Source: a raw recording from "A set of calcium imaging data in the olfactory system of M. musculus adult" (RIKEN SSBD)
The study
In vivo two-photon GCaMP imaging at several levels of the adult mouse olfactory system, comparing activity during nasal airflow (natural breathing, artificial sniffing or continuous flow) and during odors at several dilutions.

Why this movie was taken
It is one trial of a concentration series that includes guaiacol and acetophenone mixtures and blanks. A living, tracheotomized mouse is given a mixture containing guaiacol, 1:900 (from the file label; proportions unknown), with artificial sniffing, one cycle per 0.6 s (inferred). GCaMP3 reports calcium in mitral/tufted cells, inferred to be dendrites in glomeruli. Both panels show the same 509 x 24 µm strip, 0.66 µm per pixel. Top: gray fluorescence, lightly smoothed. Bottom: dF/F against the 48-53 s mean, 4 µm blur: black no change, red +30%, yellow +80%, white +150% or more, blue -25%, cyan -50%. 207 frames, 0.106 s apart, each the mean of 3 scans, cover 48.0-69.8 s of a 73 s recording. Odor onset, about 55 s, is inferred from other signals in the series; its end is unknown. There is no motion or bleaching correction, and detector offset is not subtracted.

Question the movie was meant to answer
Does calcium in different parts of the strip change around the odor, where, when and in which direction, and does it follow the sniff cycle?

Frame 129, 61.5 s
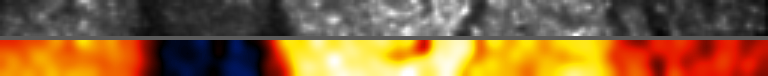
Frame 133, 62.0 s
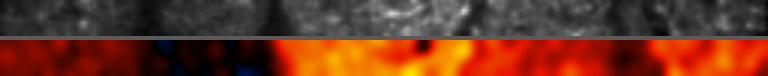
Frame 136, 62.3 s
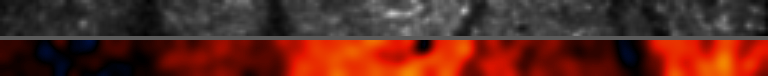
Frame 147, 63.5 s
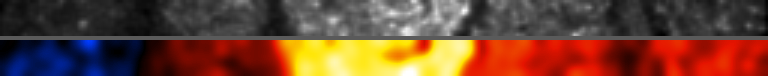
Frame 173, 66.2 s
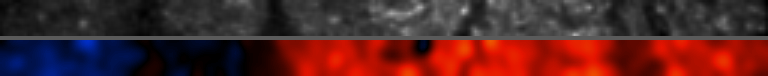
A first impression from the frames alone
Second excitation of the arc territory after the main response has collapsed, with a different partner pattern from the first. Seen: calcium bottoms near 32% at 62.5 s, climbs to about 100% by 62.8 s, then crests every sniff with falling height until about 66 s. The second event is not a small copy of the first. The domain past the bounded one, the second group recruited at onset, now goes 5-10% below baseline, and the bounded domain is not suppressed. Inference: if weak leftover odor simply re-stimulated the strip, the domain past the bounded one should also rise, because the summary reports that a weaker dilution raises it. The different combination therefore favours an odor-offset response, release from inhibition, or unequal clearance of mixture components. None of the three other odor trials reportedly shows the surge, so a one-off delivery fault is still possible.

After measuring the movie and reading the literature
Smell glomerulus fires again after odor ends
In one of four odor trials, the one with the least diluted odor, one patch of a mouse's smell centre almost fell silent for one sniff as the odor ended, then fired again at about 90% of its late-odor strength and faded over several seconds; the cause is untested.

The second excitation is real, but it is one event: 1 of 4 odor trials, 0 of 1 blank, with no repeat at this dilution. In the 1:900 guaiacol-mixture trial, calcium in the territory holding the bright arc falls as the odor ends, then more than triples its dF/F between 62.50 and 62.82 s (0.55 to 1.88). It crests every sniff and fades with a constant of about 3 s. All 39 tiles of the territory rise, against 0 of 99 in four neighbouring domains and 0 of 39 in the same territory in each other movie. The active dendrites match those of the odor response (r = 0.87).

Removing calcium decay gives drive of 10.9, 8.4, 2.3, 9.9, 8.7, 8.1 in successive sniffs. One sniff is nearly skipped and the next is about 90% as strong as late in the odor, whatever decay constant is assumed between 0.20 and 0.40 s. The bounded and far-right domains keep following the sniffs, so the pump did not stop. Scan averaging, smoothing or colour scaling would affect all domains and movies alike.

The "different partner pattern" is not special. In 4 of 4 odor trials, but not the blank, the left domain drops below baseline, the bounded domain recovers and the right domain climbs again. The left domain also loses most of its airflow rhythm after each odor, so its silence is weak evidence against odor at the nose; whether it could still answer odor is untested.

The cause is untested: no odor, valve or pump record exists. I slightly favour leftover or re-delivered odor, about 48%. The arc is the strongest responder and hardly follows plain airflow, and tails in the right-hand domains last longest in this trial. Against it, simple clearance cannot skip a sniff, so a second puff or pause must be added. I had also read the later sniff timing of the surge as a weakening stimulus. A control removed that support: other domains shift later after odor in 4 of 4 trials, and the differences are smaller than a frame. The arc is also not clearly first at onset; it leads the left domain by under one frame.

A true offset response or release from inhibition, about 35%, explains the gap better, and the arc's crests sag most during this odor. But 0 of 3 other odors that excite the arc as strongly leave a surge.

The nearest paper opened, PMC3578271, describes offset responses and rebounds around glomeruli. What may be new is a second wave in an already excited territory after one near-skipped sniff. The probable source paper was not readable and may contain this trial. Repeats with a photoionization detector and varied odor duration would decide.

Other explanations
1. Odor-offset response or release from inhibition in A (about 35%). For: one-sniff gap then near-full return; A's crest falls most during this odor (3.31 to 2.56; others 3.46-3.87 to 3.01-3.31), fitting stronger inhibition or adaptation. Against: 0 of 3 other odor trials that excite A at least as strongly show it; needs sniff-locked input for ~4 s. Test needed: varied odor duration; not possible here.
2. Unequal clearance of mixture components or lifting of antagonism (about 12%). For: only A returns. Against: components unknown; no single-component trials.
3. Pump irregularity or state change (about 4%). Against: at the skipped sniff B and F keep their size (B 2.9, neighbours 2.8 and 3.3; F 5.4, neighbours 5.1 and 5.4).
4. Motion, focus, saturation, averaging or display artefact (about 1%). Against: checks.
The first reader's argument that leftover odor should also raise L is not decisive, because L is unresponsive to airflow after every odor and 1:8100 already drives it nearly as much as 1:900 (1.65 against 2.02), so it is no guide to a weak residue.

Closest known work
Nearest opened: PMC3578271 (passages). OFF responses tied to odor offset in 3% of responding juxtaglomerular cells in the text and 2% of 91 responding glomerular regions; some inhibited neurons rebound. Same: calcium rise after offset in a glomerular region. Differs: OFF is a separate response class there; here an already excited territory fires again after a one-sniff gap. Only that combination is left as possibly new, in one trial.
PMC6397952 (passages): some mitral/tufted cells respond to concentration decrements; spikes, no glomerular second wave in passages read.
PMC3610170 (passages): odor offset can give apparent responses through sniff bursts in awake mice; here sniffing is artificial and constant.
PMC8059884 (passages): glutamate input that returns slowly after offset; no skipped sniff in passages read.
PMC4672005 (passages): adaptation and a citation to olfactory afterimages, not opened.
PMC7335155, PMC11908152, PMC4219419 (opened): no match for offset or rebound.
PMC13116878 (passages): airflow drives many glomeruli; no offset rebound in passages read.

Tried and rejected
Slow monotonic clearance alone: rejected, drive 8.4, 2.3, 9.9, robust to decay constant 0.20-0.40 s. Missed pump stroke at 62.2 s: rejected. Motion, duplicated frames, saturation: rejected. Light spread from neighbours: rejected, 39 of 39 tiles in A, 0 of 99 in L, B, R, F. Averaging of 3 scans, smoothing or colour scaling: these can blur times by ~0.1 s but would act on every domain and movie alike. Special partner pattern: rejected, follows every odor. Timing shift as evidence of a weakening stimulus: withdrawn after a check. Phase from sniff frequencies fitted per movie in a check: unreliable, replaced.

